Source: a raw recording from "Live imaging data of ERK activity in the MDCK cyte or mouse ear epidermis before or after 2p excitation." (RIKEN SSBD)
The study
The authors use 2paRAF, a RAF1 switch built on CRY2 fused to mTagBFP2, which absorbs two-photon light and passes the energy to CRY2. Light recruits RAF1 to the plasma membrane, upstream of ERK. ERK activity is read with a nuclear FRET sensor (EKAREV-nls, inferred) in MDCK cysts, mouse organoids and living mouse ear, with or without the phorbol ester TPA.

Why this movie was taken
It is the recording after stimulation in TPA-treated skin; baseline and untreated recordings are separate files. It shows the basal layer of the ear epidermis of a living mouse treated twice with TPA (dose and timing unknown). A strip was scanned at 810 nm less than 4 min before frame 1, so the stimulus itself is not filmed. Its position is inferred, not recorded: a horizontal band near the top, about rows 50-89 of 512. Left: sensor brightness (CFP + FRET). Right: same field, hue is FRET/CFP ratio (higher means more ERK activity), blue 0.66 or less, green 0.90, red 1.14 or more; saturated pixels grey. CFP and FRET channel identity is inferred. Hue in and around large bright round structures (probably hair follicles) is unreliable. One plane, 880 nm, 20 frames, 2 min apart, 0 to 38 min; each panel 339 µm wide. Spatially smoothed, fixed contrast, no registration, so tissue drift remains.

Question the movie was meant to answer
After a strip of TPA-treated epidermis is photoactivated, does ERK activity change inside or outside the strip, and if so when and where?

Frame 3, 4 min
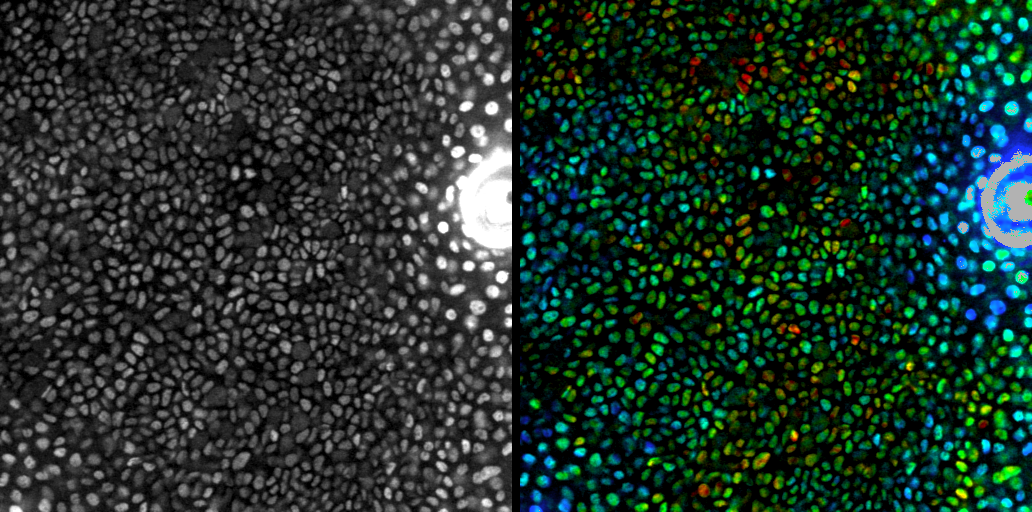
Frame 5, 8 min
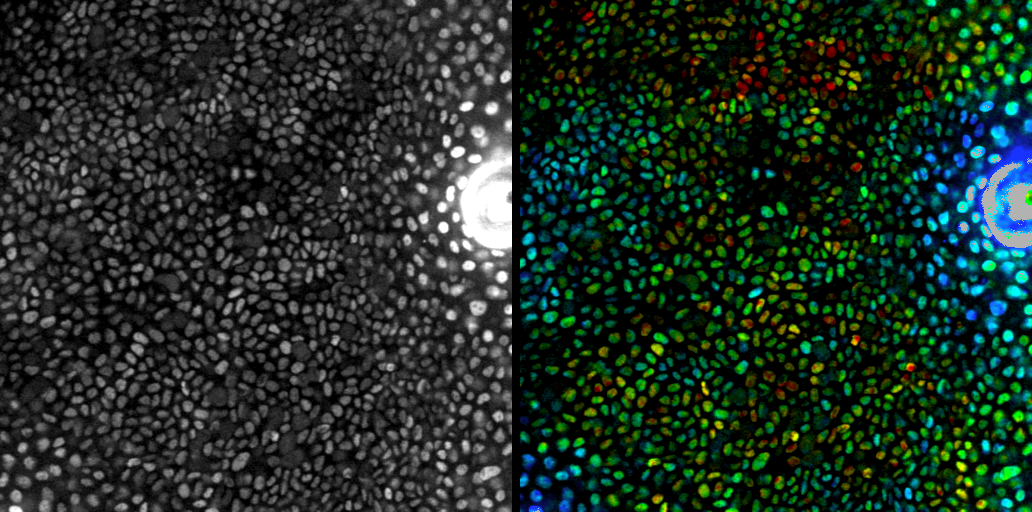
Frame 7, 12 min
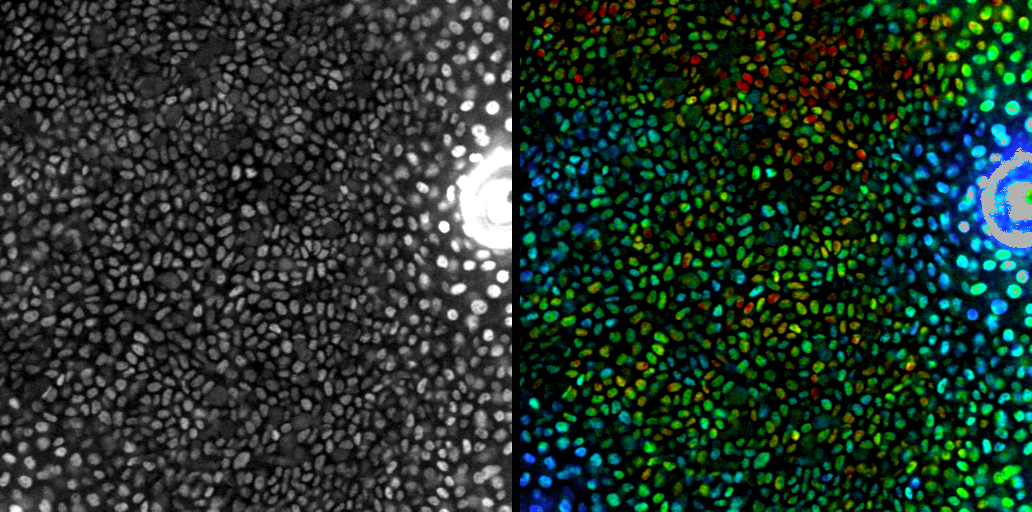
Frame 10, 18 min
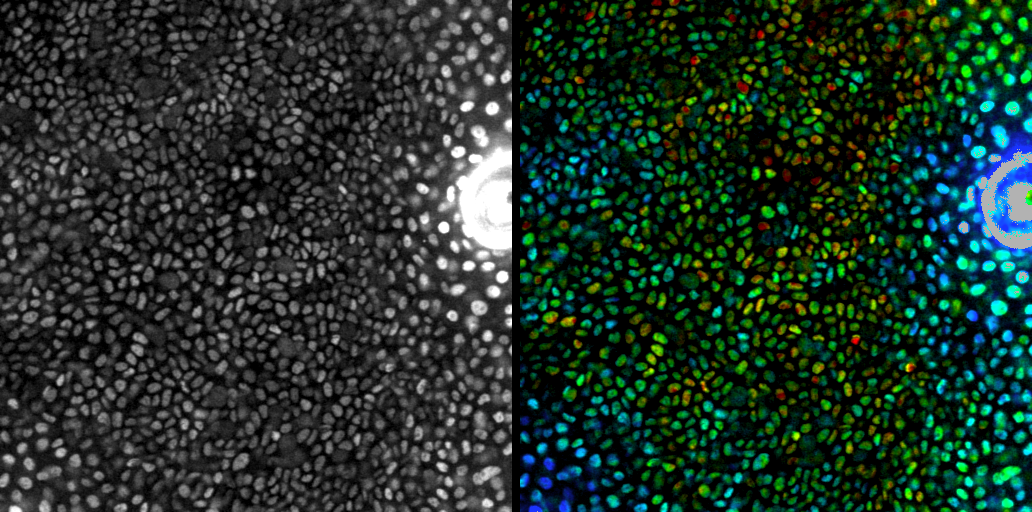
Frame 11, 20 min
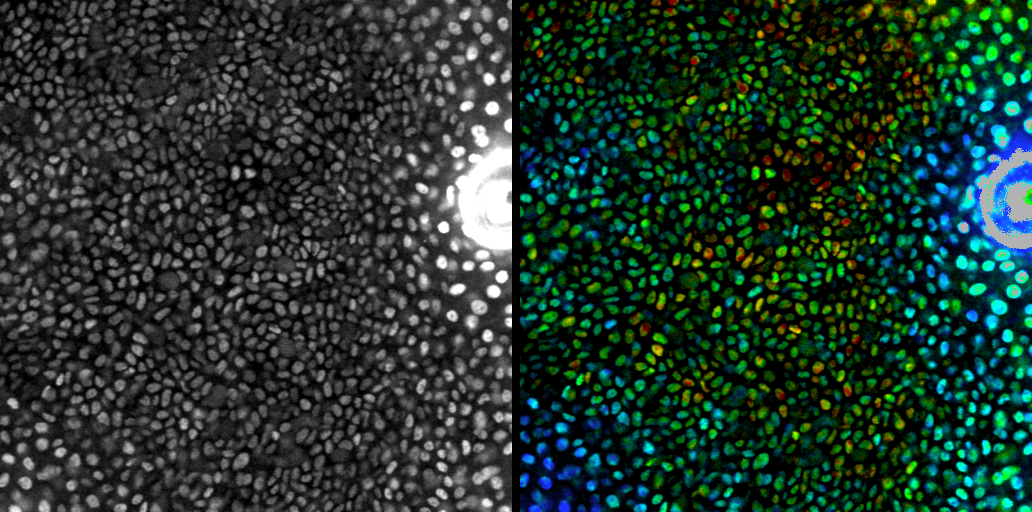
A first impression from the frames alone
ERK activity leaves the lit strip as a delayed, ordered pulse in TPA-treated skin, faster and farther than spontaneous spreads. Frames: the strip peaks at 8-10 min, the rows beside it at 12-16 min, cells about 30-70 µm below at 18-20 min, and mid-field cells at 24-26 min, while nearer cells have already fallen. The decline behind the front in cells that were probably never lit argues for a self-terminating relayed pulse. Earlier work attributes such spreads to EGFR ligand shedding. The apparent speed, about 8 µm/min, is well above the 1.5 µm/min cited in the notes for spontaneous spreads (PMC4337632). Inference: TPA makes the tissue more excitable, or separate bursts merged with the relayed pulse and inflate the speed. Weak scattered light with a dose-dependent latency is a less likely alternative.

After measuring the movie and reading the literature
ERK pulse spreads from lit strip in TPA skin
In one recording of TPA-treated mouse ear skin, switching on a growth signal in a strip of cells was followed by a pulse of the same signal moving about 80-100 micrometres through one patch of neighbouring cells, at about 6 micrometres per minute, no faster than an unrelated pulse elsewhere in the same skin.

What cannot be tested comes first: there is one TPA + light movie, no sham scan and no inhibitor, so cause and carrier remain inferred.

The question was whether ERK activity leaves a photoactivated strip in TPA-treated epidermis. It does, in 3 of 10 columns. After registration and nucleus tracking, the strip peaks at 8-10 min and has recovered by about 24 min. In the sector x 140-225 µm, cells below peak at 14 min about 25 µm from the strip centre, 20 min at 50 µm and 22 min at 80-90 µm. Half-rise is delayed too, in steps (about 4, 8 and 16 min), and every level then falls. Of 62 sector cells, 46 rise and 30 of those peak on schedule, against 21.6 expected if distance did not matter; before light it is 9 of 44, and without TPA 3 of 85. The excess is real but modest cell by cell; the moving patch is plain in the maps. At the strip's time, none of 688 other origins or directions gives a comparable wave, though that template was tuned on this event. Speed is 6 µm/min.

Two parts of the first reading fail. It is not a front along the strip: the left side below it responds later, with an active patch entering from the left edge. And it is not faster than spontaneous spreads in this tissue: a bottom-left wave about 200 µm from the strip, present in the first minutes, matches it in score and speed (6-8 µm/min). The contrast with 1.5 µm/min comes from published SPREADs (PMC4337632), analysed differently.

The best explanation is a relayed pulse seeded by the lit cells (about 80%). A coincident spontaneous spread is the main rival (12-15%), because this field makes such waves. Scattered light is unlikely given the long delay at near-equal amplitude and the sharp edge without TPA. Smoothing and drift cannot move a pulse 80 µm. The link between escape and local strip strength is a trend only (rho 0.59, p=0.07).

The source paper could not be read. The file names suggest that it compares propagation with and without TPA, so the core result is probably the authors' own. The nearest paper opened, PMC4337632, already shows relayed ERK pulses in this tissue, made more frequent by TPA and less so by EGFR or MMP inhibition. What may be left is the apparent speed and the patchiness, from one field. Several TPA-treated mice with sham scans and EGFR or ADAM17 inhibition would settle both.

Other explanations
1. Coincident spontaneous SPREAD touching the strip: about 12-15%. For: one clear remote wave of equal score (bottom left, moving right, about 6-8 µm/min, starting at 0-4 min, about 200 µm from the strip) and weaker left-edge patches. Against: at the strip's time no other origin or direction matches (0 of 688), and the pre-light movie has 0 of 730 windows at 0.045 or more. Contribution of independent patches on the left and beyond about 140 µm is likely.

2. Weak scattered light with dose-dependent latency: about 3-5%. For: it could explain cells up to about 15 µm below the strip, and the TPA edge is soft. Against: cells 65-90 µm away reach half-rise only at about 16 min with near-equal amplitude; only 3 of 10 columns; sharp edge without TPA. TPA scan settings are unrecorded and TPA may thicken skin, so the edge comparison is imperfect.

3. Drift, focus or display artefact: <2%. Against a clean measurement: global brightness oscillates in both TPA movies and anticorrelates with the mean ratio (frame differences r -0.74, -0.81). Per-cell correlation is only -0.09 and -0.06, and the effect is field-wide, not a travelling patch.

4. Activation by 880 nm imaging: <2% for the relay; it may add to the slow baseline rise (0.831 to 0.867 before light).

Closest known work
Nearest: PMC4337632 (opened by passages). SPREADs in mouse ear epidermis: radius 47.7 ± 10.2 µm, 1.5 ± 0.3 µm/min (8 SPREADs), cell pulse 47 ± 15 min; double TPA raises their frequency and MMP or EGFR inhibitors lower it; wound waves 1.4 µm/min. The authors could not tell whether inhibitors block initiation or propagation. Same: tissue, TPA, sensor type, relayed pulses. What is left as new: a lit strip precedes the pulse, and the apparent speed is about four times higher by a different fit. The passages read gave no speed specific to TPA SPREADs.

PMC8548211 (opened by passages): EGFR ligands carry ERK waves in migrating MDCK cells; their loss reduces wave number without apparent change of speed.

PMC10945702 (opened by passages): PGE2-driven PKA spread in MDCK and mouse epidermis; frequency not remarkably changed by TPA. Different signal.

PMC7383902, PMC7935486, PMC7051981 (opened, search words not matched): nothing usable.

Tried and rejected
Could processing produce it? The movie is one optical plane, spatially smoothed, with ratio recovered from 8-bit hue and no registration. Smoothing could blur the strip edge locally but cannot carry a pulse 80 µm with a 12 min delay; there is no averaging over time or projection in the file as described. A single plane cannot exclude relay through layers above or below. Excerpting matters for selection: the sector and template were chosen after seeing the event.

Whole-field regression gave 10-12 µm/min, inflated by scatter; plane-wave stacking was used instead. Tile-shuffled null: of 12 windows, two clearly exceed it, both in the TPA post movie (below strip right; lower left). Two control windows exceed it marginally (0.013 vs 0.012; 0.018 vs 0.015). Below strip left in the TPA movie ties (0.022), direction upward.

Speeds of other patches: bottom left 7 (5.4-10), bottom right 7 (4-9.2), left edge 6 with unstable direction, left lower 16 (9.6-21); only the bottom-left one is also clear in the template scan. Left columns do show late peak order with distance (rho 0.33 and 0.45) but not at the relay's times (9 and 6 cells vs 6.2 and 6.3 expected), so a slower downward component there is not excluded. Upward travel above the strip could not be tested with the template (too little field).

